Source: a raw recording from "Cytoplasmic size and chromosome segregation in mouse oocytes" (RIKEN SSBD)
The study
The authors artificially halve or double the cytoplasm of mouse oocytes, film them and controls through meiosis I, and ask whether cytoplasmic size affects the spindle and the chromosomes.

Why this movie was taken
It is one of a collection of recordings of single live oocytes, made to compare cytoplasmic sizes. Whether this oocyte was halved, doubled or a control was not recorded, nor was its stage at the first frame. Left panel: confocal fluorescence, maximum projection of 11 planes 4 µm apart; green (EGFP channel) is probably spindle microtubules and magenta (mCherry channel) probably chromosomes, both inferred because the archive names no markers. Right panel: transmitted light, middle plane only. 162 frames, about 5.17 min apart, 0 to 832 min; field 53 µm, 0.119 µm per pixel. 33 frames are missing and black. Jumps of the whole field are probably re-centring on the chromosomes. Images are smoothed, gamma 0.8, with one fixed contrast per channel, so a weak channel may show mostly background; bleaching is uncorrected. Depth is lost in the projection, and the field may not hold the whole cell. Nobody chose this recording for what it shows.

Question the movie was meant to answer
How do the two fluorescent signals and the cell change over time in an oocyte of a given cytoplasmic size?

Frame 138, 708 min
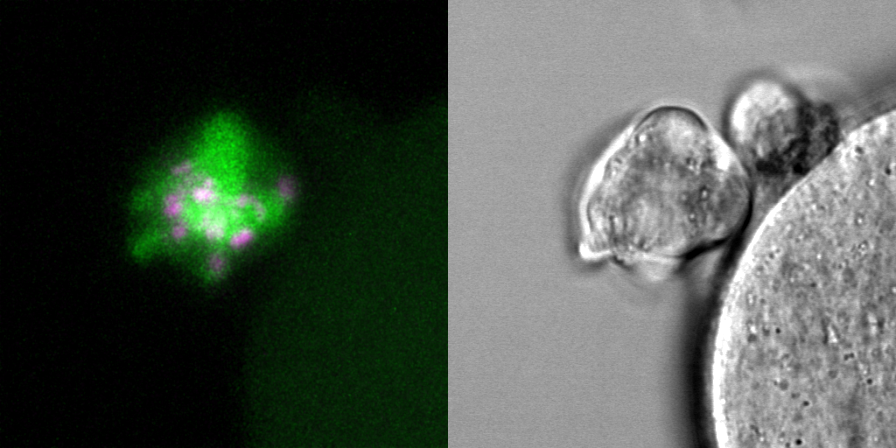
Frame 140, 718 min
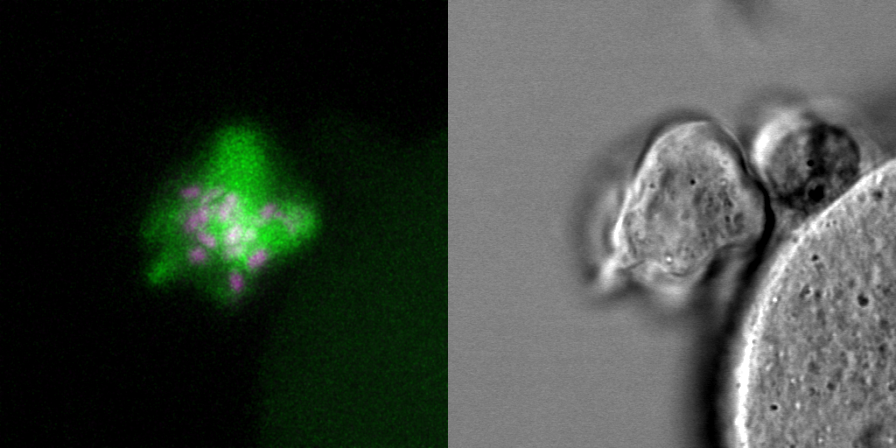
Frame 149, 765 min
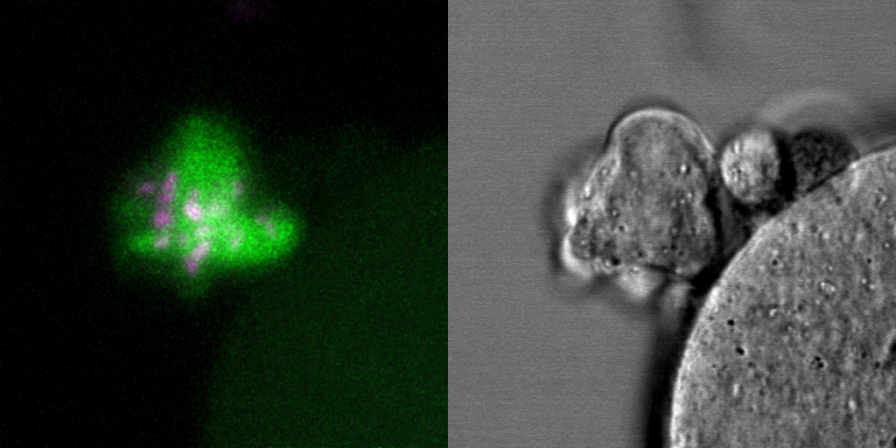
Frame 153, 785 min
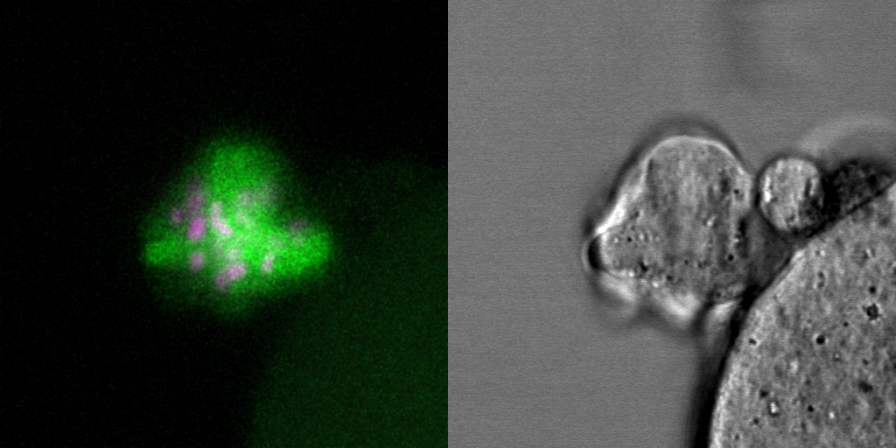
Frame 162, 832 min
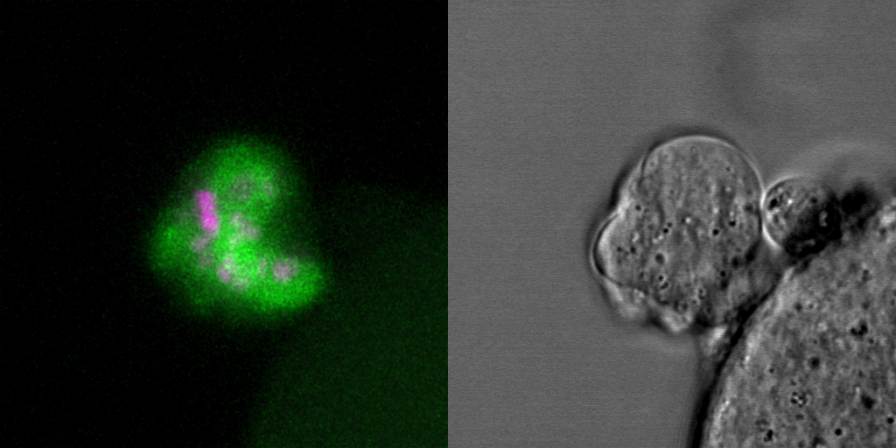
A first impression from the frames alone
Polar body holds a long-lived three-armed EGFP array whose arms match its cortical protrusions. Seen: from about 698–708 min to the end, three dense EGFP arms meet at a chromosome-rich centre and point to the upper dome, the lobe beside the oocyte and the free-side knob. The dense parts hold few granules. The array lasts over two hours without becoming bipolar. Inference: it is probably a multipolar acentriolar spindle in a very small cytoplasm, where arm length and cell diameter are similar, so arms could deform the cortex or the cortex could set the number of arms. This bears on cytoplasmic size, because the polar body is a naturally tiny cytoplasm with meiotic chromosomes. An overlay of two folded lobes, each with its own array, could look alike.

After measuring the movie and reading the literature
Polar body microtubules form uneven, changing arms
In one mouse polar body, the fluorescence that probably marks spindle fibres forms two strong arms for about two hours and a weaker third arm for the last 77 minutes, but whether this is one spindle with three ends, a bent one, or partly just the shape of the cell cannot be told.

The tests that would settle this, counting poles in 3D, staining poles and perturbing microtubules or cortex, cannot be run: the archive holds a maximum projection without named markers. The claim rests on 1 polar body; 0 of 3 other movies repeat it.

After a mouse oocyte divides, the first polar body keeps half of the chromosomes in a tiny cytoplasm. Here it is a folded, lobed cell, and its EGFP, probably microtubules, is plainly structured.

Shown. From about frame 138 (708 min) two EGFP arms reach into an upper dome and a lobe beside the oocyte, in 19 of 19 usable frames. A third arm on the free side is weak: in the outer ring it is found in 1 of 6 frames at 138-144 and 13 of 13 from frame 147, about the last 77 minutes. In 11 of these 13 it exceeds any third peak in the bipolar L17 polar body; L14 has none. So 'three dense arms for two hours' overstates it. The array also changes: C-shaped and forked before, and after frame 153 the dome arm hollows into a ring while hub and right arm form one curved band. A fourth nub appears at times. Granules are only 23% scarcer in bright EGFP.

Is it a spindle? Sharp bands, condensed chromosomes and a real spindle with a plate in L17's polar body make a microtubule array likely, but that is inference. Thickness is the serious rival. Edge distance accounts for 72-83% of EGFP variance; L17's spindle gives 56-81%, so that does not decide. In the interior, however, the fit is 0.39-0.56 here and at most 0.19 in L17, which goes against my reading. Excess EGFP in hub and right arm, and bands in earlier frames with little such fit, go for it. The dome and left arm are the doubtful ones.

Projection could produce the picture: one bent bipolar spindle, a multipolar one, or two arrays at different depths would look alike.

Cause is untested. Array and outline agree poorly at 137-142 and better at 147-162, but both come from EGFP, and an independent transmitted-light outline failed.

The source's abstract does not mention this; its full text was not accessible. The nearest opened paper, PMC7253481, reports repeated multipolar stages in MI oocytes. What is left as new is the place, a polar body. The next step is to view the original 11 planes, then score polar-body spindle polarity against shape across the collection.

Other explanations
1. Cell thickness as the main cause (about 25%). For: edge distance accounts for 72-83% of EGFP variance at 138-162, and the interior fit above is higher than in L17; L14 overlaps at its highest (0.45). Against: the whole-cell fit is 56-81% in the L17 spindle too, so that number does not discriminate; earlier frames of this polar body, 119-133, have an interior fit of -0.13 to 0.18 with clear bands; residual excess remains in hub and right arm. At a fixed 1.2-2.2 µm from the edge, EGFP still varies by 16-27% round the cell, with the right arm the strongest peak in most frames; L17 varies 5-13%, but L14 reaches 21%, and the shell also has 2-5 peaks, so this is mild support. The mask is an EGFP threshold, which inflates all fits. 
2. One bent bipolar spindle with dome and right lobe as ends, plus side bundles (about 30%, within the best explanation). For: those two arms in 19 of 19 frames; hub and right arm become one band; L14 has a bent axis. Against: no plate; third arm in 13 of 13 late frames. 
3. Two arrays overlapping in depth (about 20%). For: two folded lobes with their own EGFP bands at 119-125; ring in the dome apart from the curved band at 157-162. Against: continuous junction at 137-153. The projection cannot exclude it. 
4. Arms push out the cortex, or protrusions set arm number: untested. Array extent and EGFP-defined outline match poorly at 137-142 (r 0.12-0.25), better at 147-162 (0.41-0.73), but they share a channel. A transmitted-light outline failed, so its r of -0.09 to 0.34 is not evidence either way.

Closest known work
Nearest opened: PMC7253481 (passages). Same group; with EGFP-Map4 and H2B-mCherry, MI oocytes make multiple attempts to turn an apolar or multipolar microtubule mass into a bipolar spindle; MII spindles become bipolar within about 0.1 h. Same: multipolar acentrosomal arrays, live. Differs: in the oocyte. Left as new: only the place, a polar body, and the arms' rough agreement with its lobes, in 1 polar body. 
PMC7341875 (opened, passages): cortex moulded around the anaphase spindle at polar body extrusion; one protrusion, in the oocyte. 
PMC6168559 (opened, passages): F-actin-driven spindle migration makes the cortex protrude; in the oocyte. 
PMC4501430 (not opened): MTOC fragmentation and regrouping into two poles; not polar bodies. 
No paper on first polar body spindle polarity appeared; the search covers only open titles and abstracts.

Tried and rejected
Whole-cell edge-distance fit: does not discriminate, L17 scores as high. Granule exclusion: weak. Chromosome count: 6-14 blobs from frame to frame, unusable. Centroid-centred arm count: unstable. Transmitted-light outline: failed, it took in the out-of-focus halo and the oocyte edge. Lead or lag of arm versus bump: not measurable, the cell turns and focus shifts at 133-142. L17 frame 162 (aspect 1.89) was left out of the control range; reason not checked. A first contour plot failed. The first draft counted 20 frames; recounting a check gives 19.

